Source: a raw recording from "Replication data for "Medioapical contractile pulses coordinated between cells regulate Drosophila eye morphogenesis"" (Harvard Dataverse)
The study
The authors image the apical surface of the retina in intact, living Drosophila pupae, through the opened pupal case, while the cell lattice is remodelling. The deposit covers wild-type eyes with F-actin and myosin II reporters, laser ablation in single lattice cells, and eyes overexpressing Rho1.

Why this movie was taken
It is one of several wild-type recordings of F-actin, labelled Eye 1 of Figure 1. The eye is wild type apart from the reporters (inferred from the figure), and no stimulus is listed. Grey is Utr-GFP, which reports F-actin. Each ommatidium has four central cone cells and two primary pigment cells, framed by secondary (edge) and tertiary (corner) lattice cells and bristles. Single panel, 63x confocal, 0.085 µm per pixel (field about 51 µm wide), 146 frames about 6.2 s apart, 0 to about 14.9 min. Pupal age is not in the file; the paper's measurements are at 28 h after puparium formation. There is one plane per time point, probably a projection of a thin apical stack, so depth is lost. Brightness may change with bleaching or focus, and black borders are probably from drift correction.

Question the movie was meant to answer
How, if at all, do F-actin distribution and apical cell shape change over minutes in the unperturbed retina, and in which cells?

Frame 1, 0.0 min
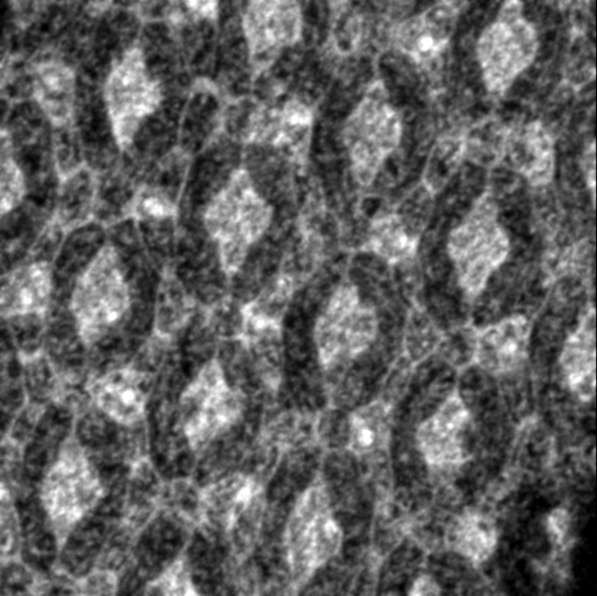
The pupal retina is an epithelium of repeating ommatidia, and here their apical faces are settling into a honeycomb. At the centre of each unit, four cone cells form a compact, diamond-shaped cluster rich in F-actin, so dense in Utr-GFP that the borders between the four are hard to pick out. Two primary pigment cells wrap each cluster; their broad apical faces carry little F-actin, and a thin actin-lined junction marks where they meet at the cluster's poles. Secondary and tertiary lattice cells fill the narrow spaces between ommatidia, with fine junctional actin and a patchy meshwork across their apices. The actin-rich groups with a very intense spot at alternate corners are most likely bristle organs, the spot probably being the packed actin of the shaft or its socket.

In other epithelia, actomyosin at junctions and across the apex pulls on cell contacts while adhesion and neighbouring cells resist, so apical area can fluctuate. Recording every 6 s without perturbation tests whether lattice cells do this, and whether cone and primary cells join in.

At this moment the cell types are in place, but lattice cells differ in apical size and actin content, some with brighter patches near vertices. Those differences could be phases of a cycle or stable; one frame cannot tell.

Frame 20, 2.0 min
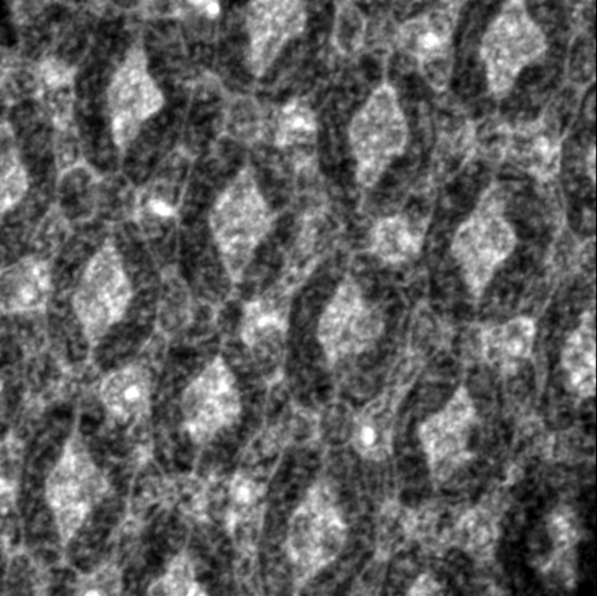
Over two minutes the lattice cells are remodelling their actin and apical outlines individually, while the basic ommatidial pattern holds. Between two ommatidia in the lower part of the eye, the small lattice cells near a corner start with crisp, rounded outlines. From about 1.3 min those outlines blur, and by 2.0 min roughly parallel actin-rich strands run along the edge toward the bristle group. These could be junctions lying close together, or actin cables assembled across the apices; a slight focus shift could also contribute. Elsewhere, actin next to an upper bristle group becomes confined to a more compact patch, so the changes are local rather than a uniform brightening.

Cone clusters stay actin-rich and diamond-shaped, but they are not static: in the lower-left cluster the right-hand cone cell loses some of its actin by about 1.5 min and has regained part of it by 2.0 min. Primary cells stay actin-poor. Lattice and cone cells are therefore both turning over apical actin, probably through local assembly and disassembly of the cortical network. No cell has yet shown a full contraction and re-expansion, so pulsing remains unproven.

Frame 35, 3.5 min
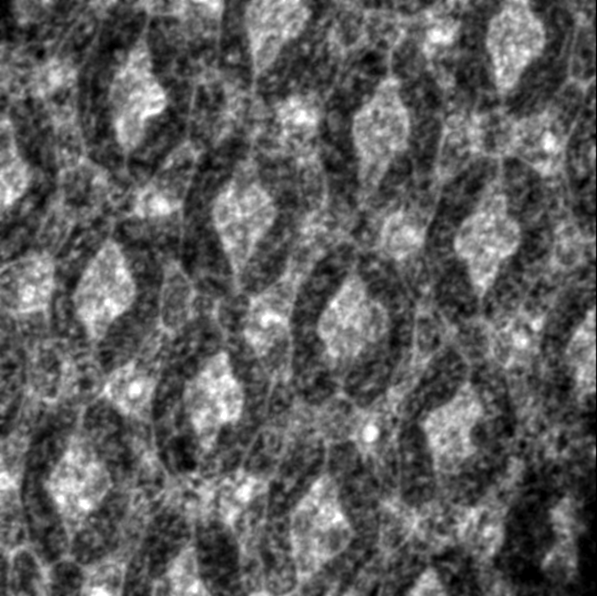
Actin is redistributing within cone clusters as well as in the lattice, one cell at a time. In the lower-left ommatidium, bright Utr-GFP foci stand out from about 2.7 min while the right-hand cone cell thins its actin to roughly 70% of the cluster's level by 3.0–3.6 min, so that a round apex with a brighter border begins to show and the cluster looks less tapered. Its upper-right neighbour instead gains an actin-rich focus in its lower tip at about 3.0–3.5 min, probably as its polar cone cell exposes more apex or assembles actin there. Neighbouring clusters are therefore not changing in unison.

Lattice cells also differ from one another. Near the upper edge, an oval cell with a crisp outline loses it as actin fills its place, while an edge cell left of centre sharpens its junctional outline, with an actin mesh or ring still lying inside that outline. This contrast argues against focus alone and fits local assembly and disassembly of medial actin. The parallel strands seen at 2.0 min have become less distinct, so they were probably transient. Primary cells remain actin-poor, and no cell has clearly completed a contraction cycle.

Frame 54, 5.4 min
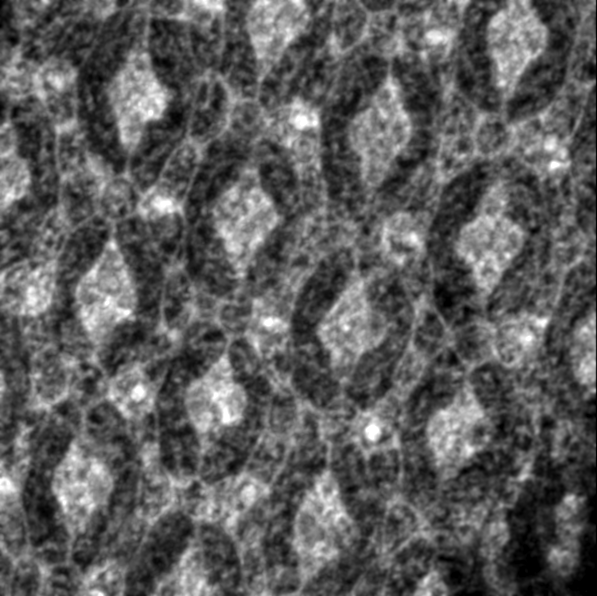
Lattice cells are now reversing earlier changes, the first evidence here for fluctuation of medial actin rather than steady narrowing. The edge cell left of centre, which carried an actin mesh inside a sharp outline at 3.5 min, clears that mesh from about 3.8 min and has a dark apex by 4.7–5.4 min, while its long borders stay about 2.6 µm apart. An oval cell beside the upper-left ommatidium also clears its central actin and shows a crisp boundary by about 4.8 min. Near the lower-left bristle group, one lattice cell loses its outline around 4.1–4.5 min, shows a small ring by 5.1 min and looks broader at 5.4 min. That sequence resembles a contraction and relaxation, probably driven by medial actin assembling and then dispersing, but a softer focus midway means one cell is not proof.

The cone cluster right of that bristle loses the bright focus in its lower tip by about 4 min and looks compact by 4.5–4.8 min, so cone apices are also reshaping. Primary cells stay actin-poor, but not wholly quiet: toward the right of the eye, the left-hand primary cell of one ommatidium thins its sparse mesh from about 4 min, leaving a dark patch by 5.0 min.

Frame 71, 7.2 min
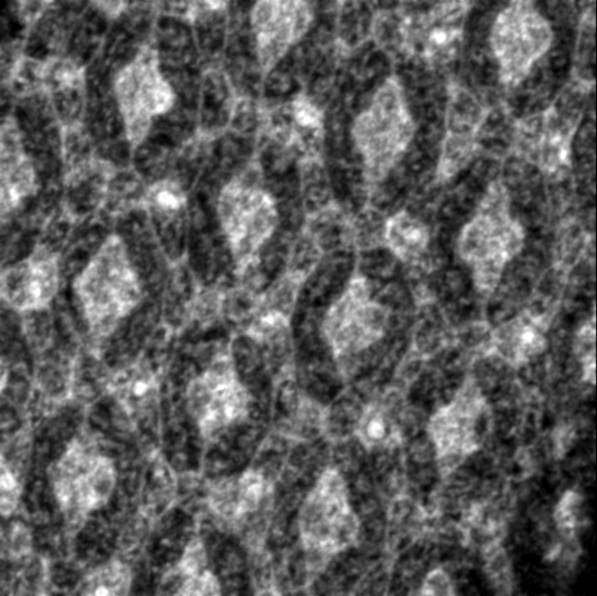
Lattice cells around one bristle group are now remodelling their actin while their outer junctions stay almost in place. Between the upper-left ommatidium and the bristle, an edge cell with a crisp oval outline at 5.4 min blurs along one side from about 6.1 min and narrows only slightly, its long borders remaining more than 2 µm apart at 7.2 min. Below the bristle, a wedge-shaped lattice cell regains a sharp junction along one side without a clear gain in width. On the bristle's other side, a cell takes on a round, actin-rimmed outline by about 6.4 min, which persists. Farther down, the edge cell beside the lower-left ommatidium carries a dense medial actin patch inside an open outline. Medial actin is probably assembling in some cells and dispersing in others, with junctions that yield little; actin alone cannot show tension.

The strongest change is in a single cone cell: the right-hand cell of the lower-left cluster loses actin from about 6 min and falls to roughly 60% of the cluster's level by 7 min, becoming a dark, round apex with a bright rim as the cluster becomes less elongated. The primary cell that was thinning its mesh reaches a low near 6 min, about a third below its starting level, and then begins to recover.

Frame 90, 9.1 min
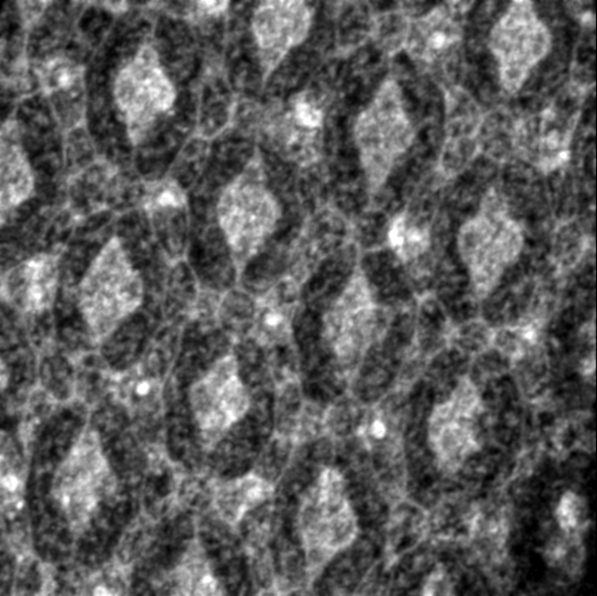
Lattice cells that were filled with actin are now clearing it. Between the lower-left ommatidium and the bristle group to its right, an edge cell holds a medial actin patch at 7.2–7.5 min inside borders already about 2.5 µm apart; by about 8.6 min that medial signal has fallen by roughly 40%, exposing a dark, rimmed apex, while the borders barely move. Just left of the bristle above it, another lattice cell's hazy actin gives way by about 8.2 min to a crisp, rounded outline that lasts to 9.1 min. A round corner cell near the centre-left does the opposite, reaching its highest medial actin at about 8.6 min, so neighbours are out of step. Medial actin has probably disassembled in the clearing cells; whether their apices also relax is not evident from so small a border movement.

The lower-left cone cluster, least elongated near 7 min, regains a tapered upper tip from about 8 min, and its dark right-hand cone cell recovers from roughly 60% to nearly 80% of the cluster's level by 9.1 min. Cone actin and apical shape therefore change reversibly. The primary cell that had lost about a third of its sparse mesh near 6 min also regains it by about 9 min, a slow local fluctuation at low signal that is too isolated to call a pulse.

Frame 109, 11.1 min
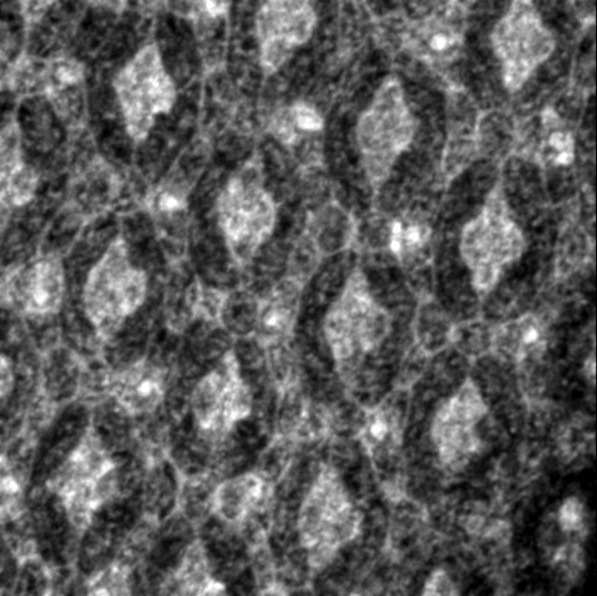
Individual cone cells keep changing their actin independently of their partners. In the lower-left cluster, the right-hand cone cell, which had regained most of its actin by 10.5 min, dims again slightly, so at 11.1 min the dense actin has a notched outline. In the next cluster to the right, the left-hand cone cell, already the dimmer part of its cluster, drops further between about 9.8 and 10.8 min. Medial actin has probably thinned in single cone cells, letting borders hidden at 0 min emerge.

Lattice cells also remain out of step. The edge cell right of the upper-left ommatidium, clear at 9.1 min, fills with hazy actin while its borders stay nearly 3 µm apart. Beside the lower-left ommatidium, the edge cell that cleared near 8.6 min stays actin-poor and widens modestly, its outline enlarging by about a tenth to reach roughly 14 µm² near 11 min. Near the centre-left, a round corner cell loses medial actin as the small square cell touching it keeps a dense patch. The bristle group beyond the lower-left edge cell is filled at 9.3–9.8 min and becomes an actin ring by 10.8 min, so clearing of apical actin is not limited to lattice cells. Primary cells stay actin-poor, with only slow, weak changes.

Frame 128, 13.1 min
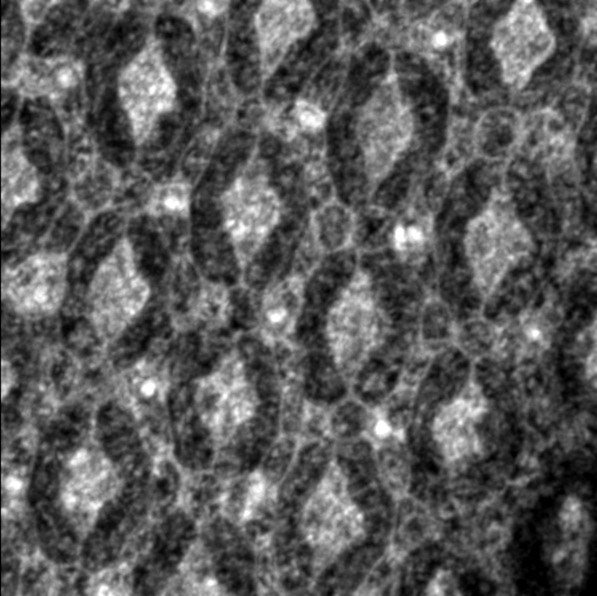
One of the two cone cells that dimmed regains actin while the other does not, so cone cells recover individually. In the lower-left cluster, the right-hand cone cell refills by about 12 min and the cluster becomes compact. In the next cluster to the right, the left-hand cone cell stays dim, at about 60% of its cluster's level, and that cluster's lower polar cone cell also begins to lose actin from about 11 min. The right-hand cone cell of the lower-right ommatidium stays dimmer still and leaves a deep notch. These opposite outcomes argue against a field-wide focus effect, although overlap of neighbouring apices could mask a dim cell.

In the edge cell beside the lower-left ommatidium, the outer junctions move in only slightly, but by 12.9–13.1 min actin inside them forms a ring around a small dark hole, as expected if a medial network is assembling within the apex. The bristle ring nearby persists. Near the centre-left, a small square lattice apex with an actin rim fills at about 12.1 min, then loses its crisp edge, while the round cell touching it is at its clearest. Other lattice cells clear, including one left of the lower central bristle, which is round and actin-poor by 12.3–13.1 min. Primary cells show no clear pulse.

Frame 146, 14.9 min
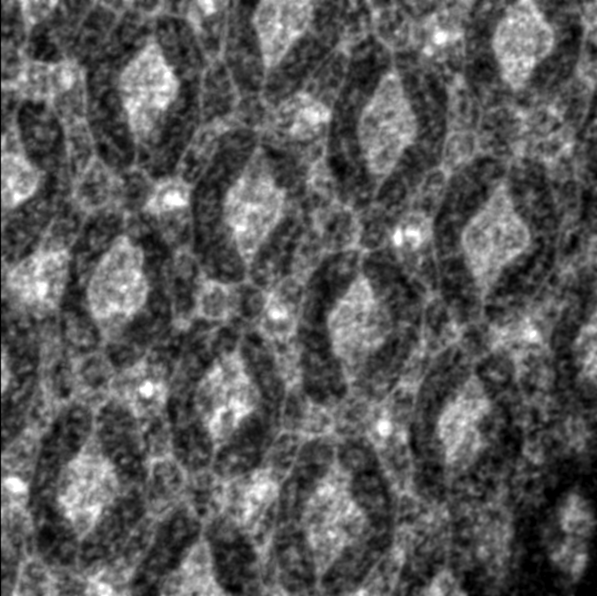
Some lattice cells are clearing their medial actin while others refill, so individual apices have gone through both phases of an actin cycle. The square centre-left cell that lost its edge after 12.1 min regains an actin rim around a clearer and somewhat larger apex from about 14.0 min. The edge cell beside the lower-left ommatidium does the reverse: medial actin rises again from about 13.7 min inside a rounded outline of nearly unchanged size. The cell left of the lower central bristle, clear at 13.1 min, fills with haze and loses its outline by 14.6–14.9 min, and a rimmed cell near the upper-right bristle softens too, while the edge cell right of centre stays open. Medial actin is thus assembling and dispersing asynchronously; whether it drives contraction would need area, myosin and tension measurements.

Cone turnover continues: right of the lower-left bristle, the lower polar cone cell is plain by about 13.7–14.0 min as a dim apex with a bright border, having lost actin gradually. In the lower-right ommatidium, the right-hand cone cell stays dim. Primary cells still show no clear pulse. Over 15 minutes, then, lattice and cone cells fluctuate locally while the ommatidial pattern holds.

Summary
The pupal retina keeps its ommatidial pattern while individual cells repeatedly rearrange their apical actin. Lattice cells alternate between actin-poor apices with crisp rims and apices filled by a medial mesh or ring. The clearest is the edge cell beside the lower-left ommatidium: filled at about 5–7.5 min, cleared by about 40% near 8.6 min, still actin-poor through 13 min, refilling by 14.9 min. Its outer junctions move far less: it never closes, and its outline changes by only about a fifth between 7 and 13 min. Neighbours are often out of step, as when the round centre-left corner cell clears at 9–13 min beside a square cell that stays filled. Medial actin may assemble with myosin and pull on the junctions, as in pulsed contractions of other epithelia (PMC7043108), but myosin and tension were not seen, and branched actin could look similar.

Cone clusters stay actin-rich but turn over cell by cell: the lower-left cluster's right-hand cell falls to about 60% of its cluster's level at 7–7.7 min and recovers by about 9.5 min, with a weaker dip near 11.1 min. Primary cells stay actin-poor; one loses about a third of its sparse mesh near 6 min and regains it by 9 min. No net lattice narrowing is established in 15 minutes.

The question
The movie answers it partly. F-actin distribution fluctuates over minutes in the unperturbed retina, asynchronously, in lattice cells and individual cone cells. Apical shape changes too, but more modestly: cone clusters round and taper, and some lattice cells, such as the small square one at 14–14.9 min, enlarge as they clear. Lost outlines and close parallel strands did not mark closed apices in the edge cells followed closely. Opposite changes in adjacent cells argue against field-wide focus or bleaching as the sole cause, although local movement in depth could contribute. Primary cells show one slow, reversible change and no convincing pulse, and their low signal could hide weak ones. Few full cycles were followed, and outlines were too faint for a reliable areal record of every cell, so the movie cannot establish periodicity, or whether actin changes before, with or after area.

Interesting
First, lattice actin changes strongly while junctions barely move; in several cells an actin ring lies inside the junctional outline, as left of centre at 3.5 min and in the lower-left edge cell at about 13 min. The medial network may be loosely coupled to the junctions or resisted by neighbours. Confidence is moderate; a junction marker with myosin and Utr-GFP would test it.

Second, cone cells change actin one at a time and on different schedules: the lower-left cluster's right-hand cell dims and recovers over roughly 3–4 min, its neighbour's left-hand cell drops at about 10 min without recovering, and the lower-right cluster's right-hand cell is already a dim notch at 0 min and dims further. This could reflect cell-autonomous Rho1 signalling, or a neighbour's apex sliding over the dim cell. Confidence is moderate; mosaic Utr-GFP with a junction marker and z-stacks would separate these.

Third, the bristle organ near the lower-left ommatidium is filled at 9.3–9.8 min, becomes an actin ring by 10.8 min and stays ring-like to about 14 min. Its support cells may share the lattice's actin machinery, or shaft movement may tilt the organ through focus. Confidence is low; socket- or shaft-specific actin and myosin reporters, with Rho1 knockdown there, could test it.

